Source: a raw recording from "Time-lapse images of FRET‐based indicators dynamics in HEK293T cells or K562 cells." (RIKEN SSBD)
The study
Clustered protocadherins are cell-surface adhesion proteins involved in neuronal self-recognition. Two HEK293T populations, transfected separately, were mixed and imaged live 24 h later. Here one expresses mouse γB2 with the donor mTurquoise2 in extracellular domain EC1; the other expresses a chimera (γB2 with EC2-EC3 from γA3) with the acceptor Venus in EC5. Both lack the intracellular domain and carry optimized linkers.

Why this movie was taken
It is one of a set of one-minute close-ups of single donor-acceptor contacts, made to compare linker versions and matched or mismatched protocadherin pairs; this is a γB2/chimera pair. Top panel, cyan: donor (405 nm excitation). Bottom, yellow: acceptor excited directly at 515 nm, not a FRET channel. Both show the same 27.6 x 7.2 µm field. One confocal plane, 60x, 60 frames about 1.04 s apart, 0 to 61.5 s. Between frames 10 (9.3 s) and 11 (10.5 s) a full-power 515 nm pulse was aimed at an undrawn 2.8 µm circle, about 51% from the left and 29% from the top of each panel. In this assay, donor brightening there indicates FRET. Lightly smoothed, fixed contrast per channel, no drift or fading correction; the brightest donor pixels saturate. 0.046 µm per pixel; temperature unknown.

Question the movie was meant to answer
Does donor brightness in the bleached spot change after the acceptor is bleached, or not, and how does each channel behave inside and outside the spot over the minute?

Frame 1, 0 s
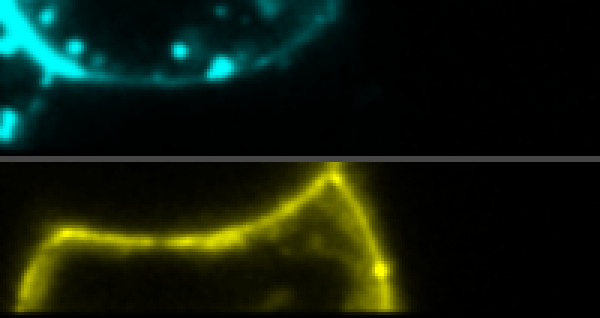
Two HEK293T cells meet along a shared border. The upper one carries γB2 with mTurquoise2 in EC1, and the lower one carries the chimera with Venus in EC5. In other work, clustered protocadherins bind across cells as antiparallel dimers, EC1 against EC4 and EC2 against EC3, which should bring a donor in EC1 near an acceptor in EC5. EC1/EC4 mainly supplies affinity and EC2/EC3 specificity (PMC5001838). Here EC2-EC3 come from different isoforms, so stable pairing is probably disfavoured, although the membranes can still lie side by side. Bleaching Venus tests this: if donors were passing energy to it, mTurquoise2 should brighten in the spot.

Before the pulse, the donor cell's lower membrane follows the same curve as the acceptor cell's upper membrane, so the cells abut at this resolution, but that alone does not show binding. Venus is about as bright along the contact as on the cell's free flanks, giving no clear sign of strong recruitment to the interface. mTurquoise2 is faint along most of the contact, including the rising stretch to be bleached. It is far stronger at the left, possibly where another donor cell adjoins, and in intracellular puncta, probably secretory or endolysosomal compartments. Ample acceptor facing little donor favours the test in one respect, since any donor able to bind would readily find Venus; the faint donor costs precision, not the fractional size of a rise.

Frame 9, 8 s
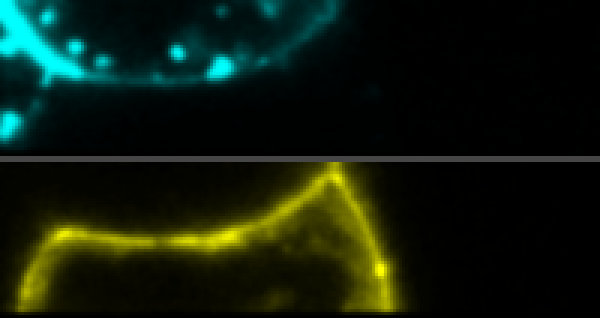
The contact holds steady through the baseline. The donor and acceptor membranes keep the same outline, and neither mTurquoise2 nor Venus builds up or clears along the stretch about to be bleached. A constant outline does not mean the proteins are still: γB2 and the chimera could be diffusing in both membranes without changing the overall pattern, and only bleaching would reveal that exchange.

The visible movement is inside the donor cell. One punctum near the strongly labelled junction gets progressively brighter over the first few seconds and then stays bright, while another shifts by a fraction of a micrometre. These are probably vesicles carrying γB2 that jostle or drift into the thin confocal plane, so the brightening is better read as movement than as new protein or a change in FRET. It is also a caution for later: a vesicle entering the target could mimic donor dequenching, whereas real dequenching should appear at the membrane right after the pulse.

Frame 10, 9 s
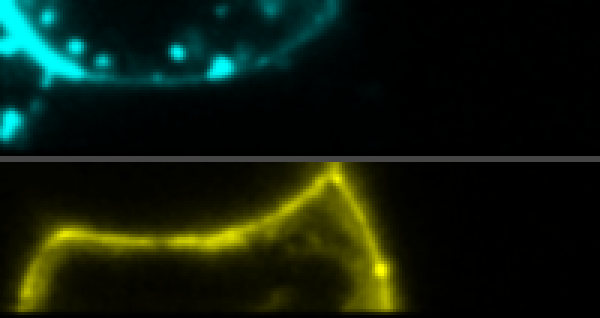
The contact is unchanged in this last image before the pulse, so it serves as the reference for the test. γB2-mTurquoise2 is still faint but detectable on the rising stretch to be bleached, and chimera-Venus still forms a continuous line along the facing membrane. The small differences in Venus brightness along the border give no sign of clustering or loss of adhesion.

The only hint of movement is in the bright γB2 compartment outside the acceptor cell's left corner, which changes shape slightly. It is probably a vesicle or membrane fold shifting within the focal plane, and it lies too far from the target to affect the result. The large punctum nearest the target stays put. With both membranes steady, a prompt, local rise in mTurquoise2 as Venus is lost would be hard to attribute to drift. Although the donor there is faint, its average in the target has varied by only about 1% from frame to frame, so a rise of more than a few per cent should show.

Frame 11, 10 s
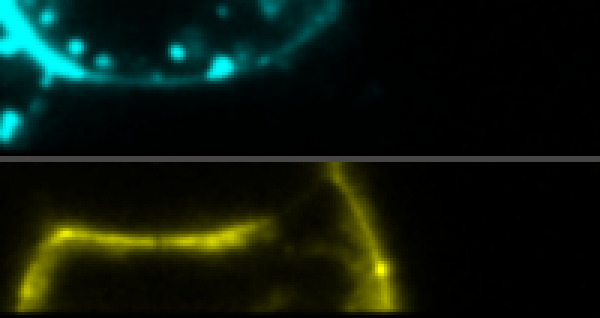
The pulse has destroyed about 90% of the Venus fluorescence on the acceptor cell's rising membrane, but mTurquoise2 on the facing donor membrane shows no clear rise. A faint Venus trace still follows the old path, and the donor membrane has not moved, so the chimera has lost its fluorescence rather than the cells pulling apart. Venus also falls about 80% in the cytoplasm beneath that membrane, and by roughly half in the cytoplasm just deeper and on the upper free flank, probably because the bleaching light reached beyond the nominal circle. The contact toward the left stays bright and then falls away over about a micrometre, so unbleached chimera has not visibly refilled the gap.

Any dequenching should be present already, since losing the acceptor frees the donor at once. The donor in the spot is only about 2% above its baseline (about 4% along the membrane itself), barely outside its flicker. In sister movies, the same step lifts the donor by about 27% at γB2/γB2 contacts and 14% at a chimera/chimera contact. A rise of that size would be obvious here, so there is little FRET, as expected if the mismatched EC2-EC3 prevents stable pairing across the cells. Absence of FRET would still not by itself exclude rare or brief binding.

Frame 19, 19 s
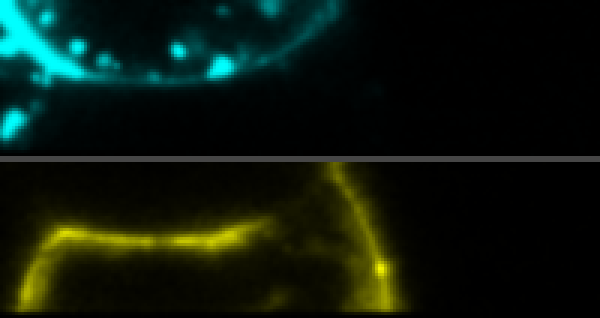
Over these nine seconds the bleached membrane and the cytoplasm behind it part ways. In the cytoplasm inside the spot, Venus climbs from about 20% to 34% of its starting level, so unbleached chimera is moving in from deeper in the cell, probably within the ER or other secretory membranes. The contact membrane gains only a few per cent, most of it in the first seconds, and Venus still ends at the same edge on the left. Surface chimera therefore probably diffuses slowly, or part of it is held in place. Since it lacks the intracellular domain, crowding or cis association is a more likely restraint than cytoskeletal anchoring, though nothing here separates these. Venus also dims about 3% along the unbleached contact, probably from repeated imaging.

With the acceptor still depleted, any released donor should stay bright. mTurquoise2 in the spot stays within about 2% of its baseline, so the slight excess just after the pulse was not sustained. This strengthens the reading of little detectable FRET at this mismatched contact.

Elsewhere, a small γB2-positive punctum appears beside the junction's spur by about 17 s, and another comes and goes inside the donor cell. Both are probably vesicles crossing the focal plane, far from the target.

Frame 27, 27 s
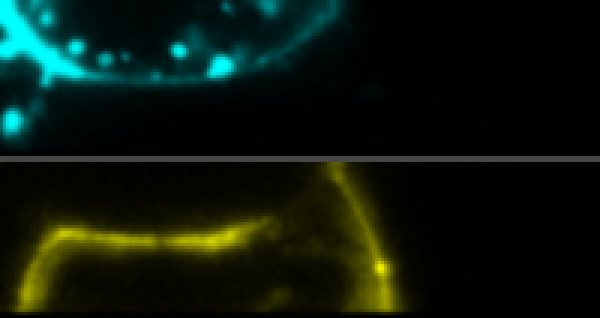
The chimera still has not refilled the bleached membrane about 17 s after the pulse. Unbleached Venus ends at nearly the same edge, with only a thin, fading trace along the old path, while the cytoplasm behind it has brightened a little further and now nearly matches that trace. A freely diffusing membrane protein, at roughly 0.1 µm²/s or more, would have blurred an edge like this over a micrometre or two by now; the small change fits movement of about 0.01 µm²/s or less. Slow or partly restricted movement at the surface therefore looks more likely, with a more mobile pool inside the cell. Bleaching above and below the plane could also have depleted the nearby surface supply. The facing mTurquoise2 stays faint, with no sustained rise, so there is still no visible sign of FRET.

The donor-side changes are again in vesicle-like structures away from the target. A small γB2 punctum moves clear of its larger neighbour by 20 s and shifts a few tenths of a micrometre, while the one beside the spur disappears. The bright compartment outside the acceptor cell rounds up, mostly after 23 s, probably by relaxing or turning within the focal plane.

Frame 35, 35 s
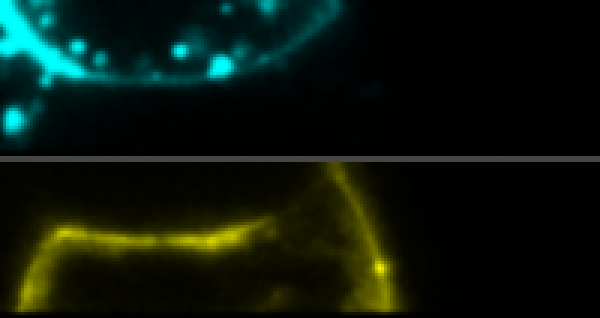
The chimera still has not refilled the bleached membrane about 25 s after the pulse. Bright Venus on the unbleached contact falls away over the same micrometre or so, and the trace across the gap is no brighter beyond flicker; it now barely stands out from the partly refilled cytoplasm behind it. The edge lasting this long strengthens the case for slow or restricted movement at the surface, though local depletion could contribute. γB2-mTurquoise2 on the facing membrane stays faint and does not rise, so neither prompt nor delayed dequenching is visible.

The donor cell's small compartments keep moving away from the target. The small γB2 punctum that had moved clear of its neighbour shifts about half a micrometre toward the contact by 28 s, fades, and is lost by 31 s, when a diffuse haze appears nearby. It probably left the focal plane; nothing spreads along the membrane to suggest fusion. Its neighbour drifts about 0.2 µm toward the bright junction, consistent with ordinary vesicle jostling.

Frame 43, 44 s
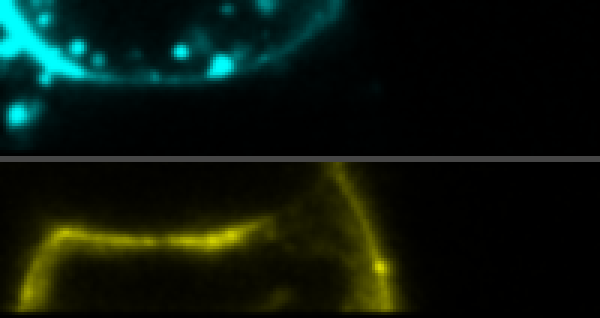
The chimera still has not refilled the bleached membrane about 34 s after the pulse: unbleached Venus ends at nearly the same place on the contact. The thin trace across the gap no longer stands out, because the cytoplasm behind it has recovered to about 42% of its starting level, or roughly half once imaging loss is allowed for. Intracellular chimera thus exchanges within tens of seconds while the surface pool hardly does. The unbleached contact is about 16% dimmer than just after the pulse, probably from repeated imaging, which could hide some slow exchange but not bulk refilling. mTurquoise2 on the facing donor membrane shows no rise, so the reading of little detectable FRET stands.

γB2 carriers keep moving away from the target. The bright compartment outside the acceptor cell creeps about 0.3 µm toward the junction, its faint tail shortening, as if a membrane-linked vesicle or protrusion were drawing in or tilting through the plane. Inside the donor cell, the haze by the contact shifts, briefly condenses at about 38 s, and by 42 s gives way to a faint, rounder punctum slightly farther inward. If this is the vesicle lost by 31 s, it had defocused rather than fused, though its identity is uncertain.

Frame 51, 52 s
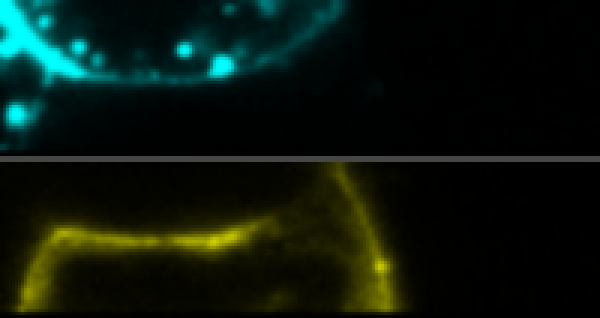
The chimera still has not refilled the bleached membrane about 42 s after the pulse. Unbleached Venus stops at nearly the same point on the contact, and the bleached membrane is no brighter than the partly refilled cytoplasm behind it. At 0.1 µm²/s, molecules would by now have spread several micrometres, more than the bleached width, so slow or restricted movement at the surface remains the better reading, with depletion of nearby Venus as a partial alternative. mTurquoise2 on the facing membrane shows no rise, so there is still no visible sign of FRET.

At the donor junction, the spur's rounded tip thins from about 48 s, probably because a small γB2-bearing vesicle or membrane fold leaves the focal plane. Inside the cell, the faint punctum that appeared by 42 s fades, returns weakly and fades again, which fits a carrier hovering at the edge of focus. A brighter one drifts about 0.2 µm toward the large compartment nearest the target, but neither reaches the bleached stretch.

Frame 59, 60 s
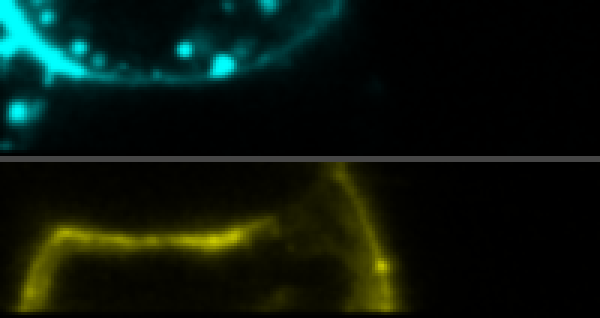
The chimera still has not refilled the bleached membrane about 50 s after the pulse, and mTurquoise2 on the facing membrane shows no rise. The test ends with no detectable FRET at this γB2/chimera contact, and weak trans pairing is a plausible reason. Venus on the unbleached contact tapers over 1–2 µm before the gap. Partial bleaching or limited diffusion could make that taper; its persistence argues against rapid exchange along the membrane. The taper has shifted only about a quarter of a micrometre, about as far as the acceptor cell's upper corner has crept outward over the minute, so even this need not be chimera moving in.

Inside the donor cell, the faint γB2 punctum sharpens briefly nearer the contact at about 54 s, blurs, sharpens again farther inward at about 57 s, then travels roughly 0.7 µm toward the bright junction by 60 s while fading. That wandering could include a short motor-driven run or be a chance drift through focus, and no fusion is visible. A punctum beside the contact barely moves, so it may be tethered there, well away from the bleached stretch.

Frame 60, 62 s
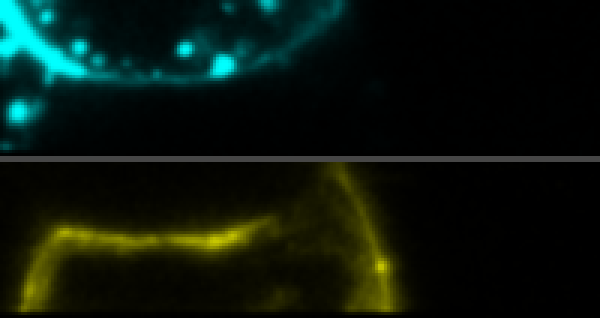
The contact ends the minute with its membrane much as the pulse left it. About 51 s after bleaching, chimera-Venus still tapers out at nearly the same place on the acceptor cell's border, while the cytoplasm inside the spot has regained about 43% of its starting Venus from about 20%. γB2-mTurquoise2 in the spot shows no rise and is slightly below its baseline. Lost acceptor without a donor gain points to little FRET at this γB2/chimera contact, as expected if the mismatched EC2-EC3 weakens trans pairing. Sister movies of matched pairs brighten by 14% to 28% and hold most of that gain for the minute, so scarce donor is not hiding a rise of that size here. A change of 1–2%, or binding too rare or brief to register, remains possible. Outside the spot, both proteins keep their distribution, apart from Venus fading by about a quarter along the unbleached contact since the pulse.

Inside the donor cell, the faint γB2 punctum that had travelled toward the junction now lies about 0.2 µm farther inward, away from the contact. That weakens the case for a sustained motor-driven run and suits jostling better. The punctum beside the contact stays put, still consistent with tethering.

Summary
Clustered protocadherins bind between cells as antiparallel dimers (EC1–EC4, EC2–EC3), which would bring donor mTurquoise2 in EC1 near acceptor Venus in EC5. Bleaching the acceptor should then brighten any donor that had been passing it energy. From 0 to 9.3 s, the γB2 cell and the chimera cell abut along a steady border. Venus is plentiful there, while mTurquoise2 is faint except at a bright junction and in intracellular puncta. By 10.5 s, Venus has lost about 90% on the rising stretch of contact, about 80% in the cytoplasm beneath it and about half on the upper free flank. The membranes stay in place, so fluorescence was lost rather than contact. The facing donor membrane does not clearly brighten. Through 61.5 s, Venus hardly refills the bleached membrane, so surface chimera probably exchanges slowly, but the cytoplasm inside the spot recovers from about 20% to 43%, so an intracellular pool does mix. Venus fades by about a quarter along the unbleached contact after the pulse, probably from imaging. γB2 puncta shift and drift in and out of focus away from the bleached stretch, as vesicles would.

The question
The donor in the bleached spot shows no sustained rise. It is about 2% above baseline in the first frame after the pulse, against about 1% frame-to-frame variation, back to baseline within seconds, and about 6% below it by the end. In sister movies measured the same way, the donor jumps about 27% at two γB2/γB2 contacts and 14% at a chimera/chimera contact, and stays raised; another γB2/chimera contact changes by no more than about 2%. Venus on the spot's membrane falls sharply at 10.5 s and stays low. Outside the spot, the donor membrane is steady apart from moving puncta, and Venus keeps its distribution but fades.

The movie therefore answers the question for this contact: the acceptor is lost and there is little or no FRET, as expected if mismatched EC2-EC3 prevents pairing. A change of 1–2% is not excluded, and absent FRET does not rule out rare or brief binding. One contact and a few sister movies are not the full comparison.

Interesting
1. γB2 is far brighter at the left junction than along the chimera contact throughout. If another donor cell adjoins there, matched γB2 may accumulate by trans binding; overlapping membranes or higher expression could also explain it. Confidence is moderate for the contrast, low for the cause. Test with a separate membrane dye, unsaturated imaging and a binding-deficient γB2.

2. Chimera-Venus barely recovers on the membrane in about 51 s, although it lacks the intracellular domain, while Venus in the cytoplasm behind it partly returns. Slow recovery also occurs at matched contacts in the set, so it does not report the mismatch. Cis association or crowding might restrain the surface pool: in other work, γB4 without its intracellular domain forms ordered arrays at cell contacts (PMC11830823). Depleted nearby surface Venus could contribute, and the mobile pool is only presumed to be ER. Confidence is high for the difference, low for the mechanism. Test with longer FRAP on contacts and free membrane, with cis-interface mutations and an ER marker.

3. A γB2 compartment outside the acceptor cell's left corner rounds up and moves roughly 0.7 µm toward the junction. It may be a retracting protrusion, a vesicle in a neighbouring cell, or a structure tilting through focus. Confidence is moderate for the movement, low for its identity. Test with z-stacks, a membrane dye and an endosomal marker.

